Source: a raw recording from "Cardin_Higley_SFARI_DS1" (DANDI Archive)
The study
MeCP2 regulates gene expression; its loss causes Rett syndrome and its excess MECP2 duplication syndrome. The collection was made to compare large-scale neocortical activity in awake, head-fixed control, MeCP2 knock-down and MeCP2 overexpression mice.

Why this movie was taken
It is one of many recordings, not chosen for its content. It shows a female CRISPR control, mouse 01; no stimulus is listed. Dorsal neocortex, both hemispheres from above, possibly rotated or mirrored. Left: GCaMP fluorescence (470 nm excitation), pooling many cells per pixel. Right: dF/F against each pixel's clip mean, black -2.5%, white +4.6%, so mid-dark grey is no change. The authors corrected for blood flow, but changes along the midline and rear veins are likely residual blood signal; mottling is noise. 200 frames, 0.3 s apart (three 10 Hz frames averaged), 0 to 59.7 s; spatially subsampled, smoothed and enlarged; no motion or bleaching correction. Scale not recorded. Wheel speed (2 s means): 5 cm/s at 0-2 s, 0 from 2 to 50 s, then 6, 12, 17, 15, 8. Face movement (0-100 session scale) varies between 15 and 64 until 50 s, then 62-73.

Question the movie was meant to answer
How does calcium signal vary across the dorsal cortex over the minute, where, how alike in the two hemispheres, and does it relate to running or face movement?

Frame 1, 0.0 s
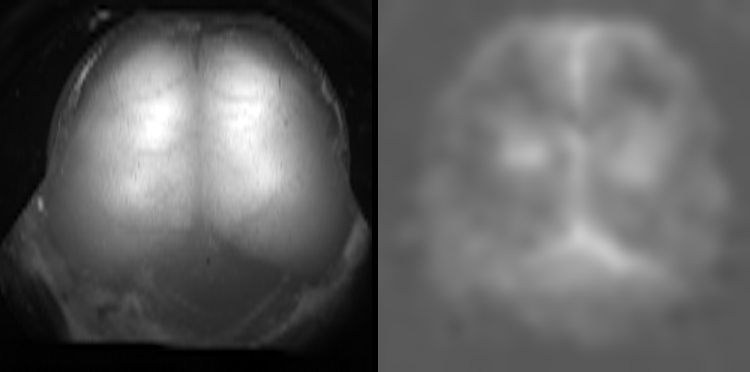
Both dorsal neocortical hemispheres of an awake control mouse are in view, separated by the midline sinus. This sinus forks toward the rear into the transverse veins, so the narrow end is probably frontal and motor cortex, with somatosensory areas in the middle and visual and retrosplenial areas behind. GCaMP brightens when calcium enters active cells, so each pixel pools the activity of many cell bodies and their processes, and the indicator's slow decay blurs individual spikes. Callosal connections and shared thalamic and neuromodulatory input usually make matching areas rise and fall together, and in other mice running and facial movement accompany broad cortical activation. This recording asks how closely that coupling holds over one minute with normal MeCP2.

At the start the mouse is walking slowly (about 5 cm/s), and cortical activity is patchy rather than global. Calcium is moderately above its clip mean in a compact patch in each hemisphere, probably limb somatosensory or adjoining motor cortex, which would fit stepping; the two patches roughly mirror each other but differ in shape and strength. Frontolateral and posterior cortex sit nearer their mean. The strongest signal follows the midline and rear veins, so it is probably residual blood signal rather than neuronal activity.

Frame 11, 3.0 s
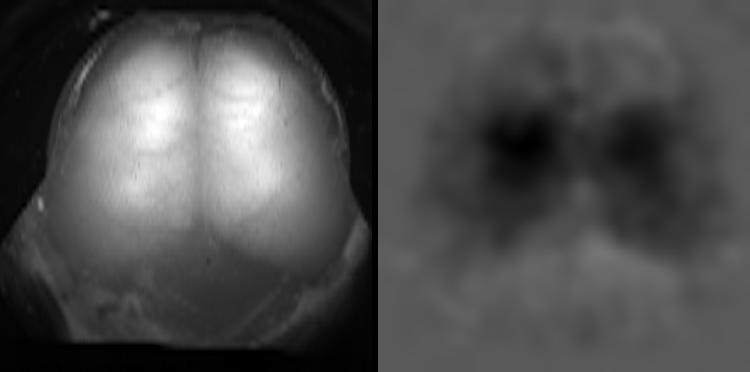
As the mouse stops walking at about 2 s, calcium falls across the middle of both hemispheres. The putative limb somatosensory-motor patches swing from above to well below their clip mean, which supports the earlier link to stepping. The likely cause is less neuronal firing as limb feedback, motor drive and arousal-related input fade, with calcium clearance and GCaMP's decay smoothing the fall. A spontaneous network lull that happened to coincide with the stop remains possible. Below the mean does not mean silent.

The hemispheres are matched but not simultaneous: one is already declining at 2.1 s while the other's patch is still slightly raised, and by 3.0 s both have mirrored troughs, deeper on the leading side. Frontal cortex and the rearmost areas fall much less, so this is a regional drop rather than a uniform one.

The brief, intense dip at the rear venous junction at 0.6-0.9 s, opposite in sign to the frontal midline, is probably blood or movement residue.

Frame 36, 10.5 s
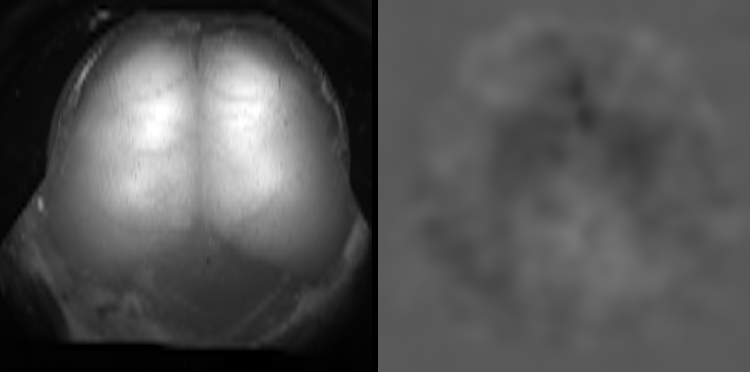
With the wheel still, the cortex keeps fluctuating, so stopping alone cannot explain its activity; this weakens the earlier link between the first fall and lost stepping input. By 4.2 s the trough has spread toward the midline and rearward, and it is similarly strong in both hemispheres. Between 4.8 and 5.4 s calcium then climbs by more than 3% in central cortex, to above its clip mean there and across frontal-medial cortex. Central cortex dips again from 6.9 to 8.1 s, more weakly and now deeper in the opposite hemisphere, rises slightly above its mean by 9.6-9.9 s, and is a little low at 10.5 s.

These swings probably reflect spontaneous synchrony during quiet wakefulness: populations fire less together, then recover together, through shared thalamic or neuromodulatory drive and callosal links. Brief arousals could contribute: face movement is lowest (32) as the first trough forms and highest (59) at 8-10 s, when central cortex averages its mean, although 2 s averages cannot time single events. The 5.4 s rebound crosses the midline while the rear venous junction is still dark, as it has been since about 3.6 s, so residual blood signal may distort its size.

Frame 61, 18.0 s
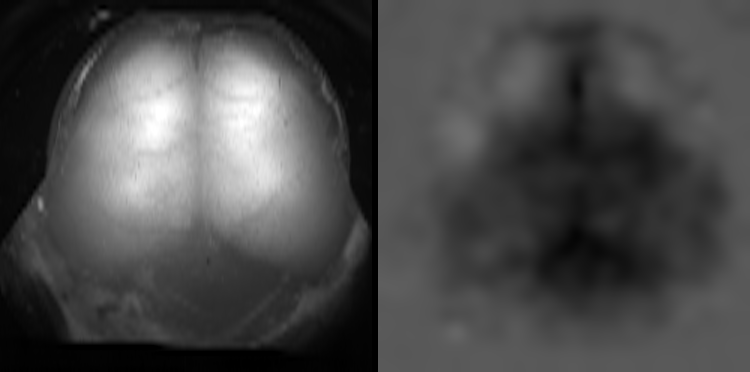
The cortex moves from local fluctuations into a broader, longer-lasting low-calcium state while the mouse stays still, so a change in running cannot explain it. Calcium dips widely from 12.0 to 13.2 s and returns to its clip mean at 13.5 s. From 14.1 s it sinks again, first in two mirrored central patches; by 15.0 s central and posterior cortex are low together in both hemispheres, and they stay low through 18.0 s.

Frontolateral cortex follows only at times. It sits at or above its mean on both sides at 15.6-16.2 s, joins the low at 17.1-17.4 s, when nearly the whole cortex is at its lowest, and is back near its mean at 18.0 s. Population firing has probably fallen across sensory and retrosplenial areas as shared arousal-related or thalamic drive weakens, with frontal motor circuits partly on separate input. Face movement drops to 17-24 over 14-18 s, which fits low arousal; in other mice, cholinergic and noradrenergic axons in cortex fall quiet when facial movement stops (PMC10238096). At 18.0 s a lateral patch is raised in only one hemisphere, perhaps local sensory or orofacial activity.

The rear veins darken at 12.9-13.2 s and again from 15.0 s, so residual blood signal may deepen these troughs, especially posteriorly.

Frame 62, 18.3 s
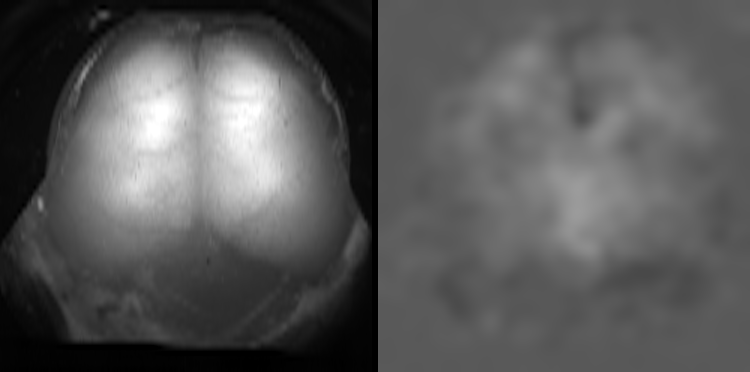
The low-calcium state ends abruptly: within 0.3 s, central cortex in both hemispheres climbs by about 2%, from well below its clip mean to slightly above it. Many neurons have probably resumed firing together, letting in calcium faster than GCaMP's slow decay would let the signal fall. The wheel is still, so running did not trigger this. Face movement averages 24 in the 2 s before and 58 over 18-20 s, so a brief arousal with facial movement is a good candidate, though the averages cannot show which came first; thalamic input or spontaneous cortical synchrony could also act.

The recovery is bilateral but uneven. It is largest along the posterior midline, probably over retrosplenial and medial parietal cortex, while the two mirrored central patches end only about 0.5% above their mean and the rearmost cortex stays near or slightly below it. Frontolateral cortex, which had already returned to its mean, rises by less than 1%. So sudden an end fits a synchronous network switch better than slowly returning arousal drive alone. Because the peak straddles the midline sinus, where the signal was darkest, residual blood signal may exaggerate it there.

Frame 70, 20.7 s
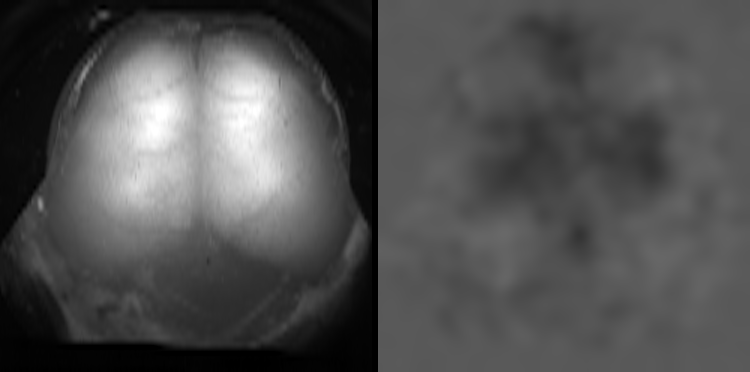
The recovery proves to be a brief burst, so the earlier "end" of the low-calcium state was only an interruption. At 18.6 s central and posterior cortex rise further in both hemispheres, while frontal cortex slips back to or below its clip mean. By 18.9 s frontal cortex is about 1% low while central cortex is only back at its mean, and by 19.2 s central cortex is low too; posterior cortex stays near its mean. Many neurons have therefore probably cut their firing, frontal networks first, letting calcium clear.

The low then changes place. At 19.5 s it is deepest in mirrored frontolateral areas. By 20.4 s frontolateral cortex is above its mean, more in one hemisphere, and the two central patches have become the trough, still present at 20.7 s. Frontal motor and central somatosensory networks are therefore probably driven partly separately, each coupled across the midline. The wheel is still; facial movement, high on average over 18-20 s, could contribute. The posterior midline reverses sign between 20.4 and 20.7 s, probably blood residue.

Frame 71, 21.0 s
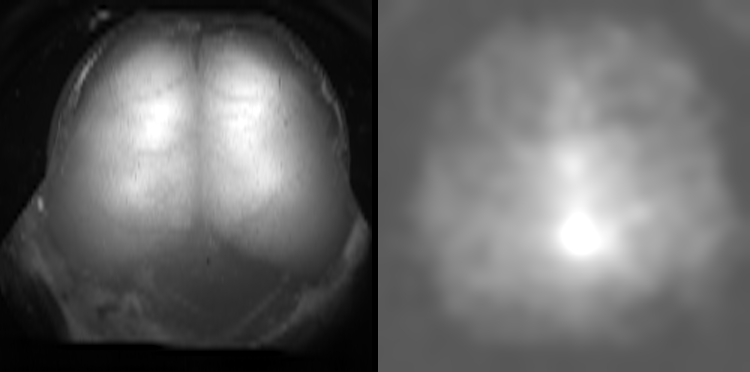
Nearly the whole dorsal cortex switches on together: within 0.3 s both hemispheres go from near or below their clip mean to above it, and the mirrored central trough disappears. The likely cause is many neurons firing at once, with calcium entry driving GCaMP up quickly. Unlike the 18.3 s burst, this one also recruits frontal and lateral cortex, which suggests a widely shared input, such as a brief arousal or thalamic volley, rather than one regional network. The wheel is still, so running did not trigger it; a facial movement could have.

The rise is strongest along the midline, over putative retrosplenial and medial parietal cortex, and weaker in frontal-central areas. Its peak, however, sits on the rear venous junction, which was dark at 20.7 s, and a weaker rise extends into tissue behind the cortex. Blood or movement residue therefore probably adds to the change, and its neuronal size is uncertain.

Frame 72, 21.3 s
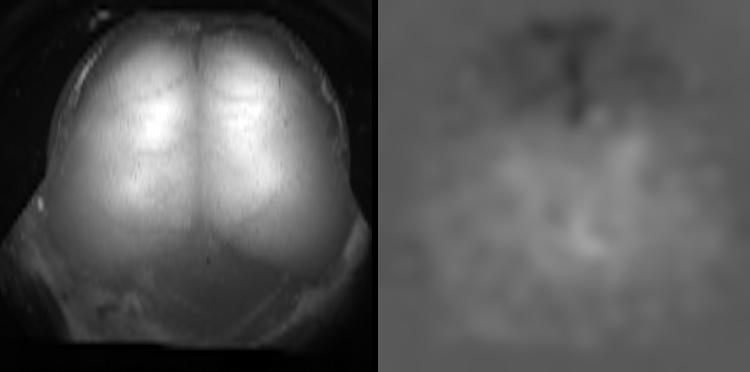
The cortex-wide activation breaks up within 0.3 s into a front-back split. Frontal cortex drops below its clip mean in both hemispheres, while central and posterior cortex stay moderately above theirs. The sustained part is probably neuronal: it is broad, and it includes a mirrored pair of slightly stronger patches in central cortex, away from the midline. Shared thalamic or callosal drive probably keeps these populations firing, with GCaMP's slow decay prolonging the signal. The same split appeared at 18.6 s, supporting partly separate control of frontal networks. The wheel is still, so running does not explain it.

The intense peak at the rear venous junction has collapsed to a weak remnant, too fast for calcium clearance alone, so it was probably mostly blood or movement residue. The frontal drop is similarly abrupt and darkest along the midline sinus and front edge, so residue probably contributes there too. This weakens the 21.0 s reading that frontal cortex was truly recruited by a widely shared input.

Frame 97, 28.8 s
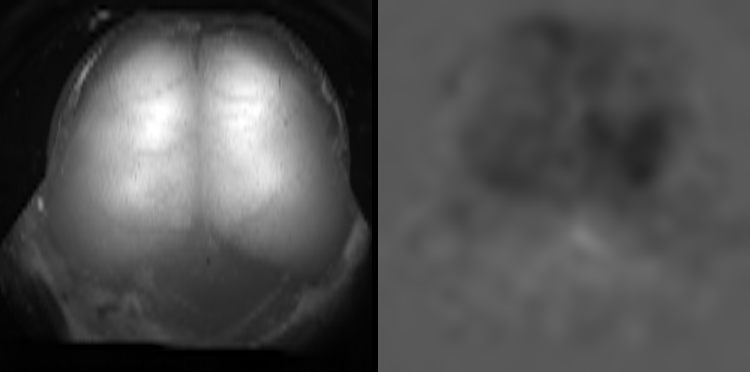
The activation gives way to a widespread low-calcium state that starts in frontal cortex. Frontal cortex is already below its clip mean at 21.3 s, central cortex follows by 21.9 s, and by 22.5 s both are well below in both hemispheres; posterior cortex sinks more slowly and is lowest at 23.4-23.7 s. The 21.3 s frontal drop was therefore the leading edge of this fall. Neurons probably reduced their firing together as shared thalamic or arousal drive waned, and face movement averages only 18 over 22-24 s. However, the midline and rear veins are darkest at 23.7 s, and darkening extends behind the cortex, so a delayed rise in blood volume after the activation, incompletely corrected, could deepen the trough.

The cortex does not recover smoothly. Central cortex rebounds briefly above its mean at 24.3 s and is low again from 25.2 to 26.1 s. At 27.0-27.3 s the mirrored central patches then jump to about 2% above their mean, as high as at 21.0 s, while frontolateral cortex rises only slightly and the rear venous junction flares less than it did then. Neurons in these putative limb areas have probably fired together in a second, more regional burst. It is gone by 27.6 s. By 28.8 s central and frontal cortex are low again, more deeply in one hemisphere, with posterior cortex near its mean. The wheel remains still throughout, so running explains none of these changes.

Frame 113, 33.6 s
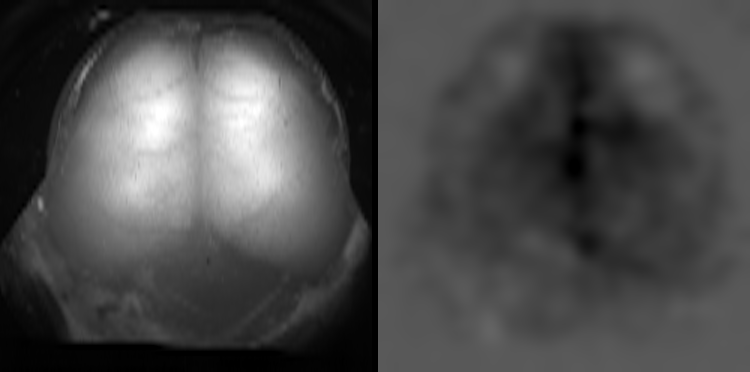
The cortex repeats the earlier sequence of a brief shared rise followed by a longer low. By 29.7 s calcium is modestly above its clip mean across central and posterior cortex in both hemispheres, erasing the lopsided trough of 28.8 s, while frontal cortex barely joins. By 30.3 s almost all of it is below the mean, so many neurons have probably cut their firing together.

The low then concentrates in mirrored central patches at 31.2 and 32.1 s, is widest from 32.4 to 33.3 s, and has partly lifted by 33.6 s. Frontolateral cortex mostly escapes: a mirrored pair of patches is raised by about 1% at 31.5 s and stays near or slightly above its mean to 33.0 s, as at 15.6-16.2 s, which strengthens the idea of separate frontal drive. Face movement is again very low, 15 over 30-32 s and 26 over 32-34 s, so this long low probably reflects low arousal rather than a facial movement.

At 32.4-32.7 s the extreme darkening follows the midline sinus and one transverse vein, about 3 s after the rise. Delayed, incompletely corrected blood inflow therefore probably exaggerates this trough, but it explains the mirrored central patches less well. The wheel is still, so running is not the cause.

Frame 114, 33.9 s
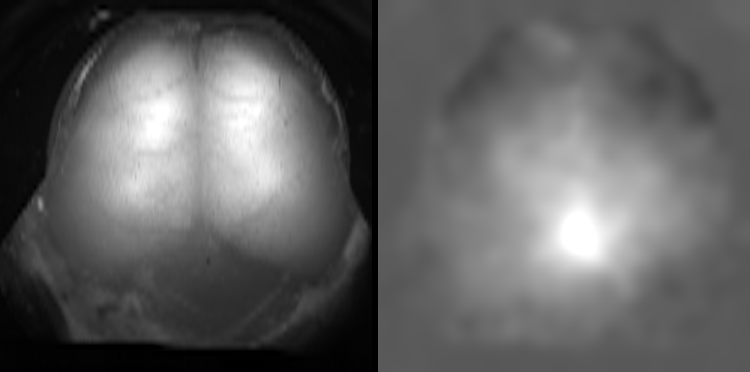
Central and posterior cortex switch from low to high calcium within 0.3 s in both hemispheres, a rise of about 3% centrally that ends the trough much as at 18.3 and 21.0 s. Many neurons have probably resumed firing together, and the rise reaches both flanks of central cortex, replacing the mirrored low patches. Frontolateral cortex does not take part: the pair of areas that had escaped the trough stays slightly below its clip mean, with only a small patch in one hemisphere falling by about 0.5%. Frontal networks therefore seem to be left out of this volley, which again suggests partly separate drive, but they do not clearly move against it.

Non-neuronal signal is a serious alternative. The peak again saturates at the rear venous junction, and a weak rise extends behind the cortex. The tissue shows no measurable sideways shift, so a lateral brain movement is unlikely to be the cause; a change in blood volume, or a shift in depth, perhaps with a twitch, remains possible. Face movement averages 26 over 32-34 s and 45 over 34-36 s. The wheel is still, so running is not the trigger.

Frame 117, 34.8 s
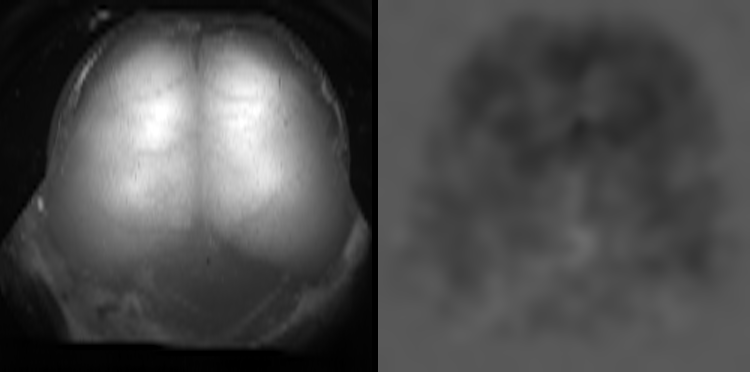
The rise ends as a fall in calcium that reaches frontal and central cortex together. At 34.2 s frontal cortex is about 1% below its clip mean across its width while mirrored central patches are still modestly above theirs, but frontal cortex had hardly risen: both regions lose similar amounts, 0.7-0.9%, in this first 0.3 s. By 34.5 s the central patches have dropped to slightly below the mean, and by 34.8 s frontal and central cortex are both low, with posterior flanks weakly low and the posterior midline near its mean. Neurons have probably reduced their firing together as shared thalamic or arousal drive faded. Unlike after 18.3 and 21.0 s, frontal networks do not clearly lead; they cross their mean first because they start lower. The central patches decline over about 0.6-0.9 s, which is compatible with calcium clearance and GCaMP's decay.

The peak at the rear venous junction collapses within 0.3 s, so it was probably mostly blood residue. The wheel is still, so running is not the cause; facial movement could contribute.

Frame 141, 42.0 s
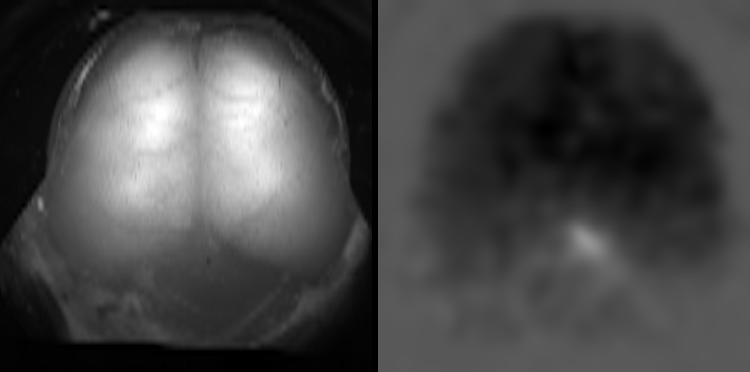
The cortex spends several seconds near or modestly below its clip mean, then enters one of its deepest low-calcium states, with the wheel still. By 36.0 s the earlier trough has mostly lifted in posterior cortex, but frontal cortex stays about 0.5-1% low until 39.3 s, with the more affected hemisphere changing, while posterior cortex stays near its mean. At 39.6-39.9 s this reverses: frontal cortex rises to about 1.5% above its mean on both sides, more than central cortex does, and is back near its mean by 40.5 s. Frontal networks can therefore stay low, or activate briefly, without the rest following, which again suggests partly separate drive.

Calcium is only mildly low at 40.8 s, but by 42.0 s nearly the whole cortex is far below its mean, frontal cortex included, and lowest in central cortex. Many neurons have probably cut their firing together as shared thalamic or arousal drive waned. Face movement averages 60 over 40-42 s, among the highest at rest, so this low, unlike those at 15-18 and 30-33 s, does not accompany a still face.

The rear venous junction has been raised for most of the time since about 35 s, flares at 40.8 s and is still raised at 42.0 s, unlike the dark veins of the 23.7 and 32.7 s troughs. Vein darkening thus does not always accompany a trough, though residual blood signal in the tissue remains possible.

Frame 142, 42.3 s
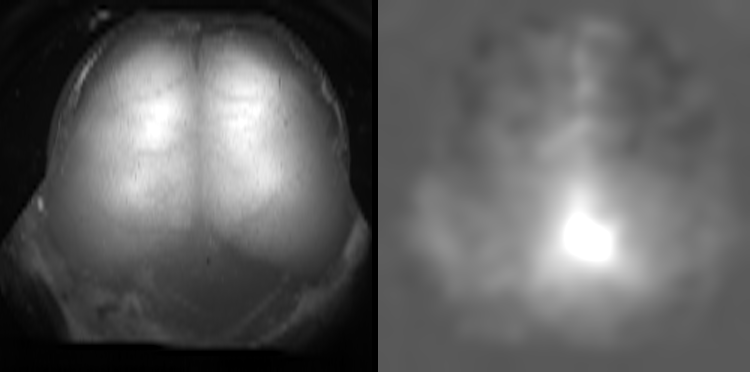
The deep low-calcium state ends in one step: within 0.3 s, central cortex climbs from far below its clip mean to near or slightly above it in both hemispheres, while posterior cortex goes moderately above. Many neurons have probably resumed firing together, as calcium entry can lift GCaMP this fast. Frontal cortex rises too, by about 1.5-2%, mostly to about its mean. Unlike at 33.9 s, when frontolateral cortex took no part, frontal networks therefore join this volley, so their exclusion is not a fixed rule. A brief arousal or thalamic volley could recruit all these areas; the wheel is still, so running did not. Face movement was already high before the rise (60 over 40-42 s) and averages 44 over 42-44 s, so it gives no clear trigger at this resolution.

The peak again saturates at the rear venous junction, which was already raised while cortex was low, and tissue behind the cortex brightens as well. Blood residue probably inflates the posterior midline and perhaps part of the wider rise. Whether cortical calcium outlasts this flare will help separate the two.

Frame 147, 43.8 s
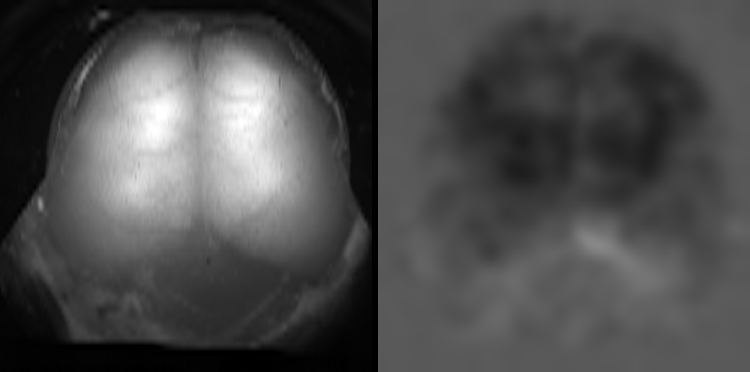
The activation lasts less than a second and gives way to another fall in calcium that begins in frontal cortex, as after 18.3 and 21.0 s. At 42.6 s central cortex holds its rise in both hemispheres while the flare at the rear venous junction shrinks, so part of the rise is probably neuronal. Frontal cortex is already slipping below its clip mean, more in one hemisphere. By 42.9 s frontal cortex is clearly low, and by 43.2 s central cortex has followed.

The trough then deepens over 0.6 s, first lopsided, then similar on both sides by 43.8 s, reaching the mirrored central patches and frontolateral cortex. Neurons have probably reduced their firing as shared thalamic or arousal drive faded, with GCaMP's decay smoothing the fall. Posterior cortex stays nearer its mean.

The junction and one transverse vein remain mildly raised, so this trough does not simply track vein darkening, although residual blood signal in the tissue could still contribute. The wheel is still.

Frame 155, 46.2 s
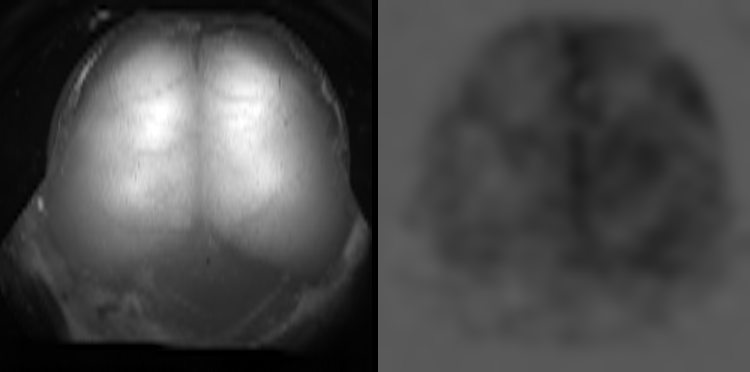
The low-calcium state moves backward and then seems to gain a vascular component. Between 44.1 and 44.7 s, small mirrored frontal-medial patches recover to about their clip mean or slightly above, more strongly in one hemisphere, while central and posterior cortex stays low. Frontal motor networks have probably resumed firing first, again pointing to partly separate drive.

That recovery is brief. From 45.0 to 45.9 s nearly the whole cortex is low in both hemispheres, with extreme darkening along the midline sinus and later at one transverse vein. This comes about 3 s after the 42.3 s activation, as it did after the rises at 21.0 and 29.7 s, so delayed, incompletely corrected blood inflow probably deepens the low. The vein darkening missing at 43.8 s was therefore late rather than absent, and the earlier part of the trough is the more clearly neuronal. Face movement averages 34 over 44-46 s, down from 60 over 40-42 s, so lower arousal may contribute.

By 46.2 s a third to a half of the darkening lifts within 0.3 s, both in the veins and in cortex, faster than blood volume usually recovers, so resumed firing may contribute. One hemisphere remains lower. The wheel is still.

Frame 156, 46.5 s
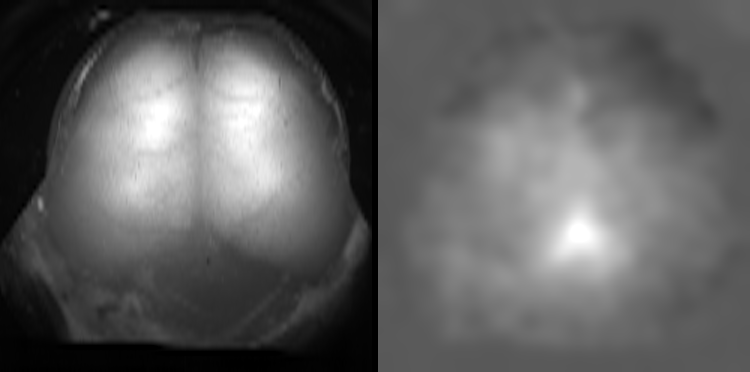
The cortex again switches abruptly from low to high calcium, as at 5.4, 18.3, 21.0, 27.0, 33.9 and 42.3 s. Within 0.3 s, central and posterior cortex in both hemispheres goes from below its clip mean to moderately above it, out to the flanks, so many neurons have probably resumed firing together. The partial lift at 46.2 s may have been the start of this switch. Frontolateral cortex rises less, to about its mean in one hemisphere, and it stays below it in the other, the side that was already lower. The shared drive therefore reaches the hemispheres unequally.

The midline sinus also flips from dark to raised, the rear venous junction saturates and tissue behind the cortex brightens slightly. The same focus at 21.0, 33.9 and 42.3 s suggests a recurring vascular event, or a brain shift in depth since no sideways shift is measurable, that inflates the rise, perhaps with a twitch; at 5.4 s, however, central cortex rose while the junction was dark. The gaps between switches, roughly 3 to 13 s, are too irregular for a fixed rhythm. Face movement averages 34 over 44-46 s and 48 over 46-48 s. The wheel is still, so running is not the trigger.

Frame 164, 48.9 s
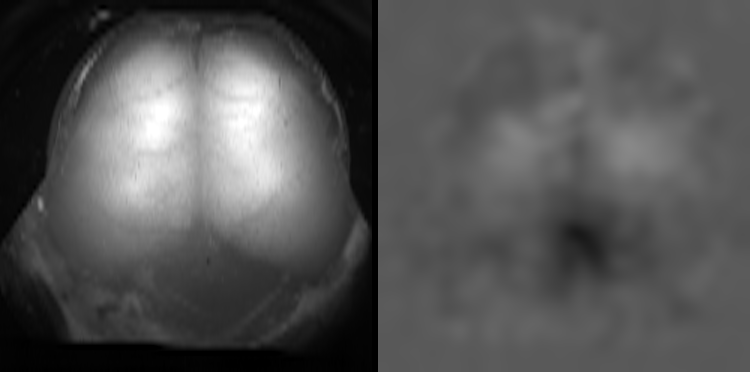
The activation collapses within about a second, then central cortex recovers about 2 s after the peak. At 46.8 s frontal cortex is already about 1% low while mirrored central patches stay above their clip mean, more strongly in one hemisphere, but both have lost about 1% in 0.3 s, so frontal networks do not clearly fall first; they started lower. By 47.4 s these patches are low, and posterior cortex has fallen below its mean too before returning near it at 47.7-48.0 s. Neurons have probably cut their firing together, with GCaMP's decay smoothing the central fall.

By 48.6 s central calcium is about 0.8% above its mean, and at 48.9 s it peaks in mirrored patches, now stronger in the opposite hemisphere. This time the rear venous junction darkens as they rise, so spread of a junction flare cannot explain the patches, and such a flare is not needed for recovery. They overlap the putative limb areas active at 0 s. Running resumes at about 50 s, so movement preparation is possible, but similar patches have appeared without it, as at 27.0 s.

